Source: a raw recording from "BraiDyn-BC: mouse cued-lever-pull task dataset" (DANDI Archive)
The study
25 water-restricted, head-fixed mice were trained over 15 sessions to pull a lever with the right forelimb within 1 s of a tone and hold it for water, during wide-field calcium imaging. The collection was made to relate cortex-wide activity to movement and to behavioural change during learning.

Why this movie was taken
It samples training day 15 of 15 in an awake male VGluT1-Cre::Ai162 mouse (VG1-GC#124, 122 days old). GCaMP6s in excitatory neurons reports population calcium, not single cells, through intact skull. Olfactory bulbs are at top, visual cortex at bottom, left hemisphere on the left. Left panel: blue-excited fluorescence, fixed contrast. Right panel: blue minus violet dF/F against each pixel's 25th percentile in the clip, -3.5% (black) to +19.9% (white); some blood-flow signal may remain on vessels. Each frame averages 9 raw frames (about 0.3 s); 0-59.4 s; spatial scale not recorded. Tones (0.2 s), each followed by a successful pull: 3.9, 37.2, 44.6, 57.1 s. Water: 4.5, 37.3, 44.9, 57.9 s. Longer pulling bouts: 4.4-6.4, 37.3-41.2, 44.9-47.8 and from 57.8 s; shorter pulls, some with licking, occur between.

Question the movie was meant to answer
Does dorsal cortical activity change around tones, pulls, licking and water, and if so where and when?

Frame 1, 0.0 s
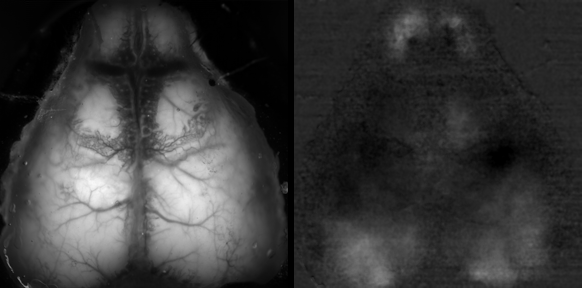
The cortex is caught at a brief uncued pull (0.2 s), 3.9 s before the first tone, with its sensorimotor areas still fairly quiet and its visual and olfactory regions moderately active. Excitatory neurons throughout both hemispheres carry GCaMP6s; spikes and synaptic input let calcium in, the sensor brightens, and each pixel pools cell bodies and neuropil from many cells. The raw fluorescence mostly maps expression, bone clarity and absorbing vessels, so activity must be read from the corrected dF/F.

In that map, posterior cortex is raised on both sides, over visual areas, and the olfactory bulbs are raised too, perhaps through visual input or arousal and through sniffing; neither was measured here. A weaker patch lies in right medial frontal cortex. Lateral sensorimotor cortex, probably including forelimb or mouth territory, sits near or below its own baseline, most deeply on the right. Because the pull falls late in this averaged frame and GCaMP6s rises with a lag, the low level probably describes the moments before the movement, though residual blood-flow signal could deepen the dip.

In trained mice, the tone is expected to reach motor cortex through auditory and association pathways. The left hemisphere largely controls the right forelimb, while touch, licking and reward return signals to cortex. The coming trials test whether activity follows tone, pull or water, events that fall within a second of one another.

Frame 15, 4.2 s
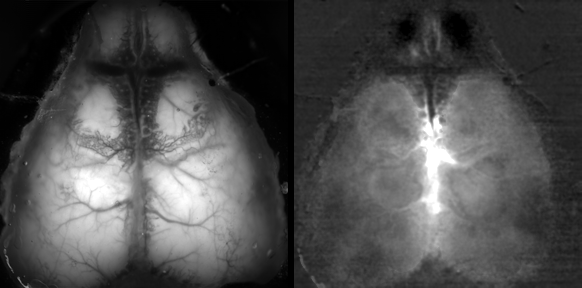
Within about 0.3 s of the tone, the signal rises across both hemispheres from a quiet state at 3.6 s. The timing fits tone-evoked arousal and pull preparation, before water at 4.5 s; this averaged frame also includes the start of the pull at 4.4 s, and only a weak midline rise is present at 3.9 s. The broad rise is nearly bilateral, with no clear left forelimb focus, so it does not isolate a motor command.

The brightest component is probably not neuronal: it follows the sagittal sinus and veins joining it, where even the raw fluorescence climbs about 25%, more than twice the rise over hindlimb cortex. Less blood in these veins would absorb less light, and the violet subtraction evidently does not remove all of it. In other mice, the large draining and meningeal veins lose blood early as locomotion starts [PMC11931294], so bracing could do the same here. The broader rise may share this contamination, though calcium entry into excitatory neurons could contribute.

Cortex also rose widely from 0.3 to 0.6 s without a tone, just after a brief pull at 0.2 s, strongly over posterior and right parietal or somatosensory areas, and faded by 1.5 s, so movement without a cue can recruit it. The olfactory bulbs then fell below baseline, right first, perhaps with altered sniffing, and stayed low.

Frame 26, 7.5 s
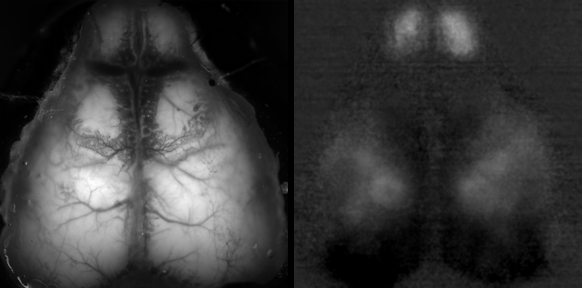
Around water delivery, excitatory activity spreads through frontal and sensorimotor cortex, then contracts to paired somatosensory foci. By 4.8 s, frontal, sensorimotor and posterolateral visual areas are raised on both sides, when pulling, reward and probably licking overlap. By 5.4 s the sinus signal has faded while the foci remain, with smooth outlines that ignore vessels, so they are more convincingly neuronal.

The foci probably cover hindlimb and trunk cortex, the right one extending toward forelimb territory. Bilateral activity, initially stronger on the right, suggests bracing or whole-body feedback rather than right-paw control alone. They stay bright at 6.9 s, after the pull ends at 6.4 s, and dim by 7.5 s; slow GCaMP6s decay or further movement could explain the lag.

The olfactory bulbs rebound from about 6.0 s, right more strongly, perhaps with renewed sniffing. Visual cortex drops below baseline by 6.9 s, through reduced drive or delayed blood-volume change.

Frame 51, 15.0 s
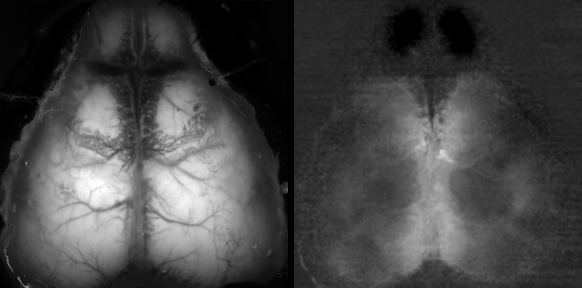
Without a tone, the cortex answers three brief pulls with short-lived activity, then enters a midline state as a fourth begins. After the pull at 8.4 s, hindlimb-trunk foci and visual cortex rise at 8.7 s, so the earlier visual dip was brief. By 9.9 s most cortex behind the frontal pole falls below baseline, through reduced excitatory drive or a blood-volume change. The pull at 10.2-10.5 s brings the strongest response: both hemispheres rise at 10.5 s, and by 10.8 s paired forelimb-to-hindlimb-trunk arcs dominate at roughly 8% dF/F before fading by 11.4 s. A fainter version, posterior midline first, follows the pull at 12.6 s. No lick contacts accompany these pulls, so limb movement or its feedback is the likelier source.

Medial frontal patches appear by 14.4-14.7 s, and at 15.0 s medial frontal and probably retrosplenial cortex are strongly raised on both sides, while the hindlimb-trunk areas stay comparatively dim. This frame just reaches the pull at 15.2 s. In other mice, cortex-wide calcium changes precede self-initiated lever pulls [PMC9671502], so preparation or arousal is possible. Sharp bright veins near the midline show residual haemodynamic signal, yet the broad bands and spared somatosensory islands suggest a neuronal component. The olfactory bulbs are already far below baseline from 13.8 s, before cortex rises, perhaps with altered sniffing.

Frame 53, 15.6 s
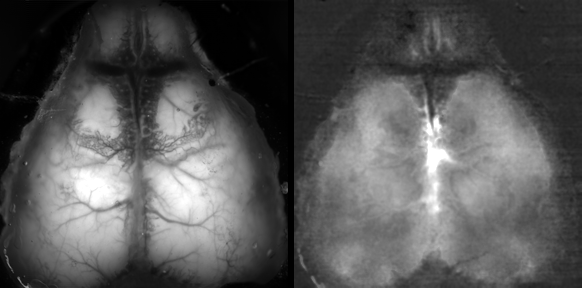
Without a cue, the cortex switches from the midline pattern to widespread bilateral activation as the mouse pulls and licks, both recorded from 15.2 s. By 15.3 s the dim hindlimb-trunk islands have filled in. By 15.6 s they stand above neighbouring cortex, and lateral frontal and sensorimotor areas, probably including forelimb and mouth territory, and patches of visual cortex have risen too. Parts of medial frontal cortex and a band in front of visual cortex lag, so calcium entry into excitatory neurons probably underlies the regional pattern. Its near symmetry suggests arousal, licking or whole-body movement rather than a right-paw command alone.

The sagittal sinus and joining veins flare by 15.3 s, as they did at the first trial, so this flare is not cue-specific and fits a movement-linked loss of blood from the large veins. The olfactory bulbs return abruptly toward baseline, right first, as vessels between them brighten; altered sniffing could contribute, but so could blood-volume change.

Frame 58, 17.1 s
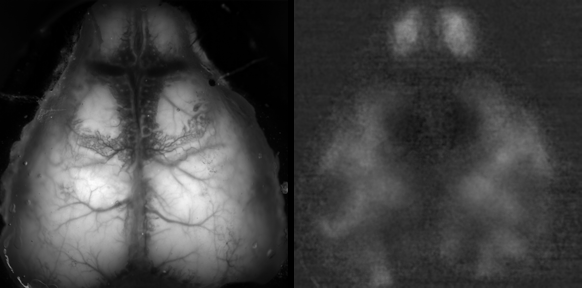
The cortex completes the activation of an uncued, unrewarded pull (15.2-16.2 s) and then quickly lets it go, contracting from a broad state to paired limb-related foci. The sinus signal fades by 16.2 s while lateral frontal and sensorimotor cortex stay raised after brightening further at 15.9 s, which supports a neuronal component there. By 16.2-16.5 s, distinct foci stand out in probable forelimb and hindlimb-trunk somatosensory cortex, slightly brighter on the right, and they outlast the pull by about half a second, as expected if limb or postural feedback and slow GCaMP6s decay extend a brief movement.

This resembles the first trial's sequence and reaches a similar size, but without a tone or water, so pulling with licking can produce much of that pattern. The olfactory bulbs again rise late, from 16.5 s, perhaps with renewed sniffing.

By 17.1 s medial frontal cortex is back at or below baseline and only weak lateral, somatosensory and visual patches remain. The broad drop within 0.3 s is fast for GCaMP6s decay alone; reduced excitatory drive may combine with a residual blood-volume change.

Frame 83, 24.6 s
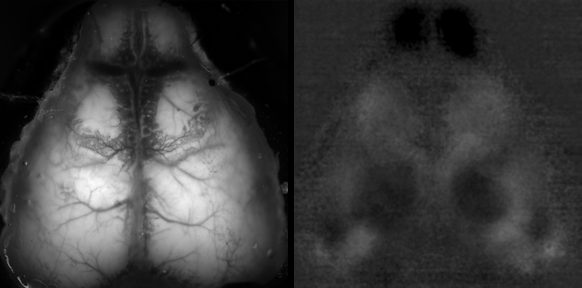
Without a tone or water delivery, the cortex responds to two more brief pulls, the second preceded by another midline state. The limb pattern is gone by 17.7 s and returns weakly as paired arcs at 18.0-18.3 s, just after a pull at 17.9 s, then gives way to posterolateral patches, stronger on the right, by 18.6 s.

At 21.0 s, medial frontal and retrosplenial cortex rise together on both sides while lateral somatosensory cortex falls below baseline, immediately before the pull of 21.3-22.4 s. This repeats the 15.0 s midline pattern, but the sinus now stays darker than the flanking bands, strengthening the case for coordinated excitatory activity. Because both episodes come at the threshold of a pull, preparation or arousal is a good candidate. During the pull the bands yield to limb areas, right forelimb and left hindlimb-trunk cortex, which last to 22.8 s.

Visual cortex dips at 23.1-23.4 s, perhaps through reduced drive or blood-volume change, and the midline bands return faintly at 23.7-24.0 s with no pull yet. By 24.6 s, frontal motor cortex and visual patches are raised around dim hindlimb-trunk islands. The olfactory bulbs are low in both midline episodes and at 24.6 s but high between them, perhaps with altered sniffing or a shared vascular change.

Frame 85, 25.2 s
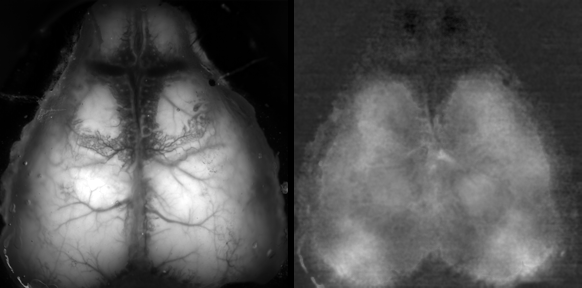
The cortex enters another uncued bilateral activation as the mouse pulls (from 24.8 s), this time with frontal motor cortex leading and hindlimb-trunk cortex following. By 24.9 s both frontal lobes have brightened, mostly around their outer margins, and visual patches have strengthened, while the hindlimb-trunk areas remain comparatively dim. By 25.2 s activity has spread through lateral sensorimotor cortex, visual cortex is brighter still, and the hindlimb-trunk areas have filled in, with the right standing out more clearly. This order would fit movement drive or arousal followed by body feedback; brief lick contact at 25.0-25.2 s may add mouth-related activity. Frames of 0.3 s cannot establish cause.

The sagittal sinus and its tributaries flare at 24.9 s and largely fade by 25.2 s as the regional signal grows. That dissociation supports calcium entry into excitatory neurons, although a general blood-volume component may add to the rise. The olfactory bulbs stay low through the flare, then recover partly, perhaps as sniffing changes.

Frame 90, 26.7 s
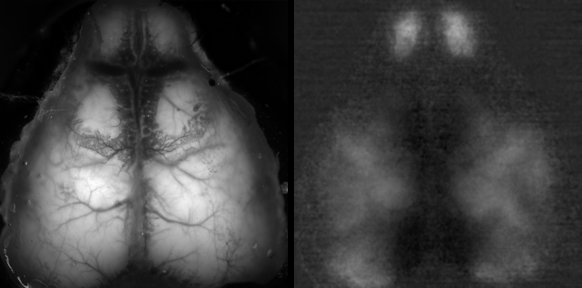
The cortex ends this uncued pull (24.8-26.0 s) as it did the one at 15-17 s: frontal drive fades first, limb and trunk somatosensory activity outlasts it, then most of the cortex falls together. By 25.5 s the hindlimb-trunk foci sharpen, and by 26.1 s each joins a bright band running forward and outward into probable forelimb cortex, with another arm reaching posterolaterally, clearest on the right. Between the arms lies a dimmer lateral area, probably whisker cortex. This map-like layout favours excitatory activity from body and limb feedback, and it lasts about half a second after the lever is released. The left hindlimb-trunk focus now briefly outshines the right, so the earlier right bias is not fixed.

Between 26.4 and 26.7 s the limb pattern dims sharply, while medial frontal and retrosplenial cortex sink below baseline, probably through lost drive plus blood-volume change. The olfactory bulbs, rising from 25.5 s, stay bright throughout, perhaps with sniffing, so the drop is not a whole-field brightness change.

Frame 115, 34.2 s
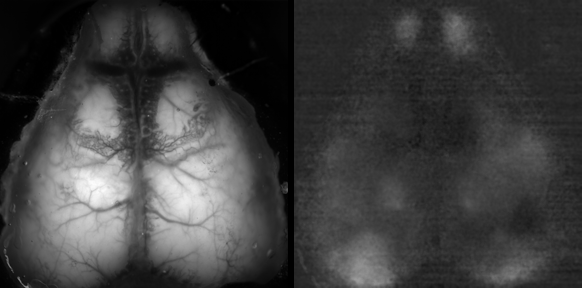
Between trials, the cortex goes through two more pull-related activations, then settles into a mainly visual state about 3 s before the next tone. At 27.9 s lateral sensorimotor and visual cortex are below baseline, sparing a small right medial frontal focus, and by 28.2 s paired medial frontal and posterior midline areas stand above dim somatosensory cortex, shortly before the pull of 28.9-30.5 s. Limb areas rise weakly at 29.1 s and fall back by 29.7 s. Late in the pull, at 30.6 s, both hemispheres are raised, most strongly along the forelimb-to-hindlimb-trunk arc, without a matching sinus flare; this favours excitatory activity, probably from movement and body feedback.

The rise is gone by 31.8 s, when visual cortex dips on both sides. Midline and frontal cortex brighten again by 32.4 s, before a short pull at 33.1 s, and from 33.3 to 33.9 s lateral frontal, forelimb and hindlimb-trunk cortex activate on both sides. Neither pull has lick contacts, so spout contact is not needed for this pattern. By 34.2 s visual cortex is raised, left more strongly, with small paired hindlimb-trunk or parietal foci. The bulbs dip with the midline rises at 28.2 and 33.0 s but rise with cortex at 30.6 s, so they do not simply oppose it.

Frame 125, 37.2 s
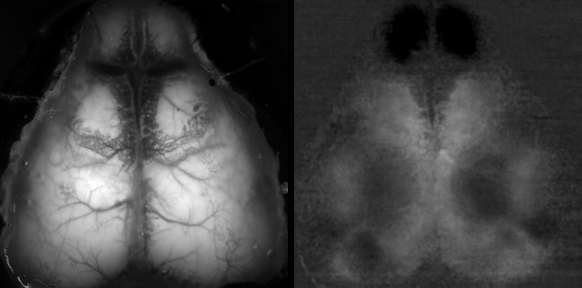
The cortex is already in a midline state when the second tone arrives, unlike the quiet state before the first. Frontal motor cortex activates first, without a cue: paired foci appear at 34.8 s and peak at 35.1 s with a weak lateral spread. By 35.7 s they have shrunk and central cortex is below baseline. No pull or lick contact is recorded here and body movement is low, which fits the missing limb-trunk follow-up; planning, arousal or an unmeasured mouth movement could explain the frontal rise.

From 36.3 s, activity shifts toward the midline. By 36.6 s medial frontal and retrosplenial cortex form continuous bands around dim somatosensory islands, so this state precedes the tone, much as it preceded the uncued pulls at 15.2 and 21.3 s. Its strengthening and spread to frontal and visual cortex by 37.2 s could include the earliest tone or pull response. The pull is listed only about 0.1 s after the tone, so the mouse was probably already preparing it. The frontal sinus stays dark, favouring excitatory activity, although one vein brightens. The olfactory bulbs fall sharply, again accompanying the midline state.

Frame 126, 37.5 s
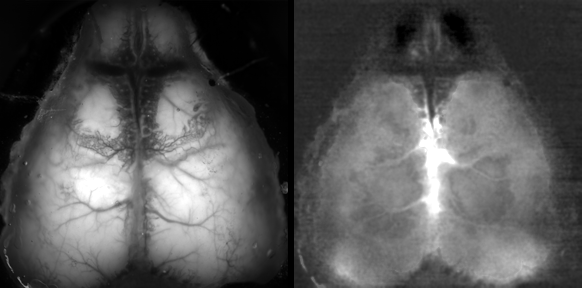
The cortex passes from the midline state into widespread bilateral activation as the second pull begins. Tone, pull onset and water all fall within about 0.1 s, so this averaged frame cannot separate cue, movement and reward; lick contacts follow only from 37.7 s. Lateral frontal and sensorimotor cortex rise on both sides, left forelimb cortex at most slightly ahead of the right, while the hindlimb-trunk islands partly fill in but stay dimmer than their surroundings, so body feedback may not have peaked. Outside the midline, right posterolateral visual cortex reaches the highest level, but visual and lateral sensorimotor areas climb by similar amounts, as arousal or widespread movement-related input would predict.

The sagittal sinus and its tributaries flare far above the cortex, as at 4.2 s and in the uncued pulls. An activity-driven inflow usually takes longer than 0.3 s to develop and would darken the sinus, so a rapid loss of venous blood with bracing is likelier, and some of the diffuse rise may share that origin. The olfactory bulbs partly recover but stay low, while vessels between them brighten.

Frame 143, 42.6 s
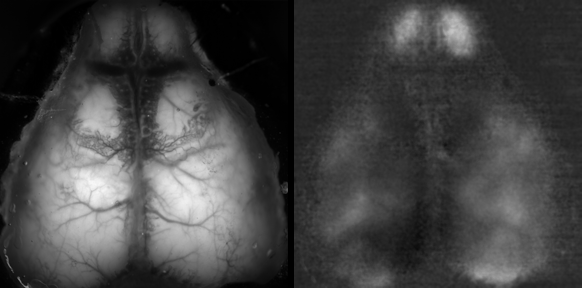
The cortex settles from broad activation into a sustained limb-and-trunk pattern while the mouse keeps pulling, then releases it after the bout ends at 41.2 s. By 38.4 s the sinus flare is gone, but the forelimb-to-hindlimb-trunk arc and visual cortex are bright, so excitatory activity probably carries this phase. The arc is stronger on the right, ipsilateral to the trained paw, which fits bracing or left-paw feedback better than right-paw command alone.

As frontal cortex fades, the hindlimb-trunk foci persist and strengthen until 40.8 s, when the left nearly matches the right. GCaMP6s decay after one brief burst cannot explain that growth; continued postural feedback probably does, with licking possibly adding drive. By 41.7 s activity extends posterolaterally, probably along the parietal-somatosensory border, as the body readjusts or moves again.

By 42.6 s only weak lateral and visual patches remain, and medial parietal and visual cortex drop below baseline, more on the left. The olfactory bulbs recover from 39.3 s, peak near 41.7 s and stay bright, again dissociating from cortex.

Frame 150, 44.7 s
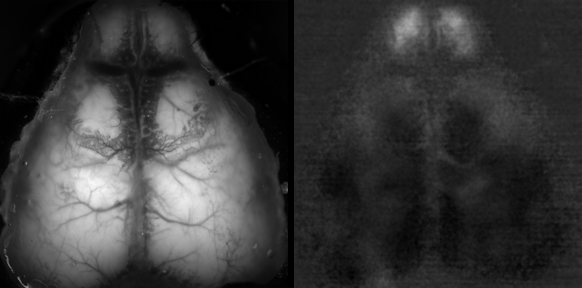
The cortex meets the third tone (44.6 s) from a low state, as with the first tone and unlike the midline state before the second, so a successful pull does not require one fixed pre-cue pattern. Residual limb activity fades by 43.2 s, then both hemispheres rise by 43.8 s along the forelimb-to-hindlimb-trunk arc and posterolateral bands, most clearly on the left. No sinus flare accompanies this, favouring excitatory activity. No pull or lick is recorded and body movement is low over these seconds, so a small unmeasured readjustment or an internally driven event is possible.

By 44.4 s the arc has collapsed and retrosplenial and medial parietal cortex lie deepest below baseline, the reverse of the midline state, probably through lost drive plus blood-volume change. At 44.7 s the frontal margins, more on the right, and a small right hindlimb-trunk focus recover slightly. This could be the earliest tone response, but the averaged frame also catches pull onset, licking and water at 44.9 s, and the sinus and a curved right vein brighten too, so it cannot be assigned.

The olfactory bulbs dip with cortex at 43.2 s, yet stay bright through its deeper fall at 44.4 s.

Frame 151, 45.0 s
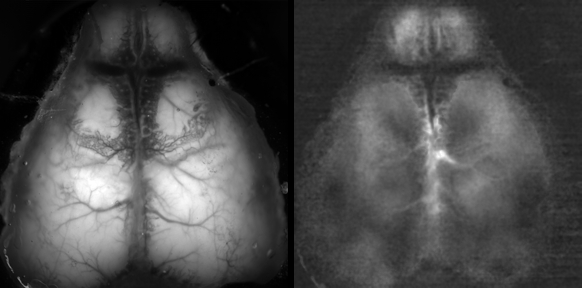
The cortex activates on both sides just after the third pull, licking and water, all at 44.9 s, late in the preceding frame, so movement, mouth and reward again cannot be separated. Activity is strongest along the outer frontal and lateral sensorimotor cortex, while paired medial frontal motor areas and medial parietal cortex lag; the left forelimb area does not stand out. The right hindlimb-trunk patch grows more than the left, perhaps from bracing or early body feedback. Because this patch and the frontal margins were already slightly raised at 44.7 s, that faint change now looks like the start of the same response, whether to the tone, pull preparation or the pull itself.

The sinus and a right tributary flare above cortex, as at the two earlier pulls despite different starting states, although less strongly. Venous emptying with bracing remains likely, and could add to the diffuse rise. The olfactory bulbs stay bright, unlike at the second pull, so bulb level does not track pulling consistently.

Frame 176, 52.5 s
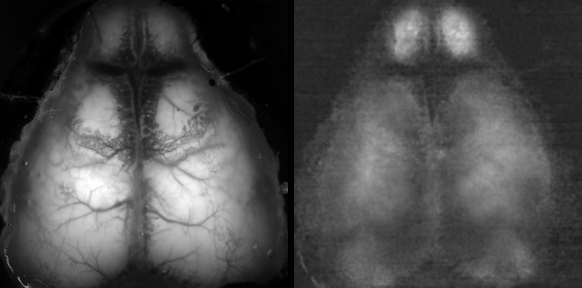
The cortex again moves from broad activation at pull onset to limb-and-trunk activity, as in the first two trials. By 46.2 s the sinus flare has largely faded and paired hindlimb-trunk foci and posterolateral visual cortex are bright. At 47.4 s, late in the pull, the foci are stronger, the right larger and extending toward forelimb cortex, while frontal cortex is dim. This growth favours continuing postural or left-paw feedback over decay from one burst; lick contacts last through the same bout.

After the bout ends at 47.8 s, activity widens rather than simply fading: lateral frontal and sensorimotor cortex climb from 48.3 s and peak near 49.2 s, during another pull (48.9-49.7 s) with licking, and remain raised at 50.1 s. By 51.3 s medial cortex and the left hindlimb-trunk area lie lowest, probably through lost drive plus blood-volume change, while lateral sensory and visual patches persist. An uncued pull from 52.0 s, with licking, brings cortex back: the sinus and right tributary flare moderately at 52.2 s, and by 52.5 s that has eased while lateral sensorimotor cortex rises on both sides. The olfactory bulbs dip at 47.4 s as the foci are bright, but stay bright through the cortical fall, perhaps reflecting sniffing.

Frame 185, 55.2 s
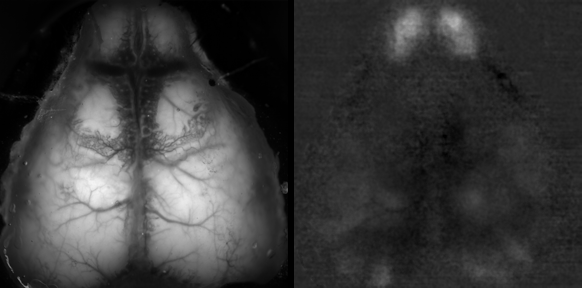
The cortex builds an uncued pull with licking (52.0-53.2 s) into another bilateral event, then loses it almost completely about 2 s before the fourth tone. Lateral sensorimotor cortex strengthens on both sides by 52.8 s, and by 53.4 s probable forelimb cortex, brightest on the right, and visual cortex are high. The sinus brightens again at 53.1-53.4 s but stays below the flanking sensorimotor cortex, so excitatory activity probably dominates here. The size matches the cued trials, so neither tone nor water is needed for it.

Medial and frontal cortex fade first, while the limb-trunk arc, a left posterolateral band and visual cortex persist to 54.6 s, more than a second after the lever is released, as expected of lingering body movement or sensory feedback. By 55.2 s only faint hindlimb-trunk foci and visual patches remain, with medial cortex lowest. Lost drive alone need not take the signal below baseline; surface vessels stand out as dark lines from 54.0 s, suggesting that delayed blood-volume increase contributes. The olfactory bulbs stay bright, then partly dim, perhaps as sniffing eases.

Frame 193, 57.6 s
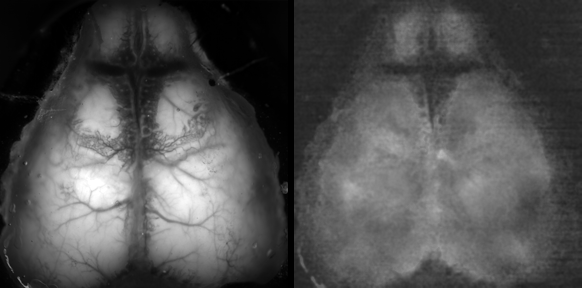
The cortex responds to the fourth tone (57.1 s) before the listed pulling bout, so cue-evoked arousal or preparation can be separated better here than in trials two and three. First, a right hindlimb-trunk focus appears at 55.5-55.8 s with a weak left partner, perhaps from a postural shift since no pull or lick is recorded; visual patches follow, and by 56.7 s most cortex is low, as before the first and third tones.

At 57.3 s, after the tone but before pull or water, both hemispheres rise, most along posterior midline and medial frontal cortex, a pattern also seen before several pulls, so preparation for this pull is as likely as a response to sound. The sinus and a right tributary flare too, so sustained pulling and reward cannot have caused that flare; startle or preparatory tensing is possible. By 57.6 s the flare recedes relative to cortex while lateral sensorimotor cortex climbs, favouring added excitatory activity. Left central and lateral patches, perhaps including forelimb cortex, stand out, hinting at drive for the right paw, although the central one overlies dense vessels and the frame reaches pull onset at 57.8 s. The olfactory bulbs dim from 56.7 s, reach their lowest at 57.0 s and partly recover as cortex rises.

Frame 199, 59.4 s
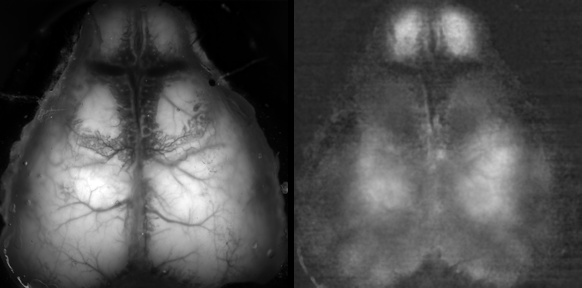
The cortex repeats the trained-trial sequence a fourth time, moving from broad activation at pull onset (57.8 s) to limb-and-trunk activity while pulling continues. The sinus and right tributary flare again at 57.9-58.2 s, separately from the flare after the tone, which strengthens the case for a venous shift with each bout of bracing or movement. Water at 57.9 s and licking from 58.0 s overlap this phase, so reward cannot be separated.

As the flare fades by 58.5 s, probable forelimb cortex brightens on both sides, most on the right, while medial frontal cortex dims. The two sides were nearly equal at 57.9 s, so the left patches at 57.6 s did not grow into a dominant right-paw command; a right bias that develops during the pull better fits left-paw or postural feedback. By 59.4 s frontal cortex is low and the paired arcs extend back into hindlimb-trunk cortex, a regional shift that favours excitatory activity driven by sustained body feedback, in seconds when the mouse's body movement is about twice its session average. The olfactory bulbs climb from 58.8 s, perhaps with sniffing or licking at the reward.

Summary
In this trained mouse, excitatory neurons across dorsal cortex raise their calcium together when arousal, movement and body feedback engage them, and the active regions change within about a second. In all four trials, cortex rose widely on both sides around the tone and pull (4.2, 37.5, 45.0, 57.3-57.6 s). Activity then concentrated in paired hindlimb-trunk areas, often with forelimb cortex, while frontal cortex dimmed (5.4-6.9, 38.4-40.8, 46.2-47.4, 58.5-59.4 s). Continuing postural and limb feedback probably sustained this phase, which was strongest when whole-body movement was high.

Uncued pulls with licking gave activations about as large (15.3-17.1, 24.9-26.7, 49.2, 52.5-54.6 s); pulls without lick contact gave mostly weaker ones (8.7, 10.8, 12.9, 18.3, 21.9, 30.6, 33.6 s). A separate midline state, joining medial frontal and retrosplenial cortex, appeared at 15.0, 21.0 and 36.6 s, and more faintly at 23.7, 28.2 and 32.4 s, usually within a second before a pull. A frontal rise at 35.1 s and an arc at 43.8 s came without recorded pulls or licks. After activations, cortex often fell below baseline, probably through lost drive plus blood-volume change. The olfactory bulbs followed their own course, perhaps with sniffing.

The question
Partly. Cortical activity changes around every tone and pull: it rises broadly and bilaterally within about 0.4 s, then shifts to limb-trunk somatosensory cortex during sustained pulling (45.0 and 59.4 s show the two phases). Uncued pulls reproduce both phases, so movement explains most of the pattern. The fourth trial separates cues best, because cortex rises at 57.3 s, after the tone but before the listed bout at 57.8 s, yet that rise resembles activity before uncued pulls. In clips from two other mice, some missed tones brought no broad rise, which also argues against a strong response to sound alone. Water never comes without pulling, so reward has no separable response. Licks occur only during pulls; pulls without them tend to give smaller responses but are also shorter. Vessel flares and only four trials limit specificity.

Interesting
1. Limb-trunk activity often favours the right hemisphere, ipsilateral to the trained paw, late in cued pulls (38.4, 47.4, 58.5-59.4 s), after nearly equal onsets. It could reflect left-paw bracing or postural feedback. The difference is small, the left sometimes matches or exceeds it (26.1, 40.8 s), and it is inconsistent in two other sessions of this mouse, so confidence is low to moderate. Paw tracking, force sensors under both forepaws and trials with the left paw could test this.

2. The midline state tends to precede pulls and coincides with low olfactory bulb signal (15.0, 21.0, 36.6-37.2 s). The pull link recurs on day 14, more weakly on day 4; the bulb link recurs on both. Preparation, arousal or a breathing state might join them; cortex-wide signals before self-initiated pulls are known in mice [PMC9671502]. Confidence in the timing is moderate, but low in the cause, since some pulls lack it and the bulbs were low at other times too. Pupil and respiration recording, with bulb electrodes, could test it.

3. The sagittal sinus flares within 0.3 s at trial onsets and at several uncued pulls. Raw fluorescence there rises up to about 25%, against about 11% in hindlimb cortex, so less absorbing blood is likely; large veins lose blood early at locomotion onset in other mice [PMC11931294]. Sideways image shift is under a tenth of a pixel, but axial motion is not excluded. The flare is clear; its cause is uncertain. Violet-channel traces, vein-diameter imaging and GFP-only mice could separate these.

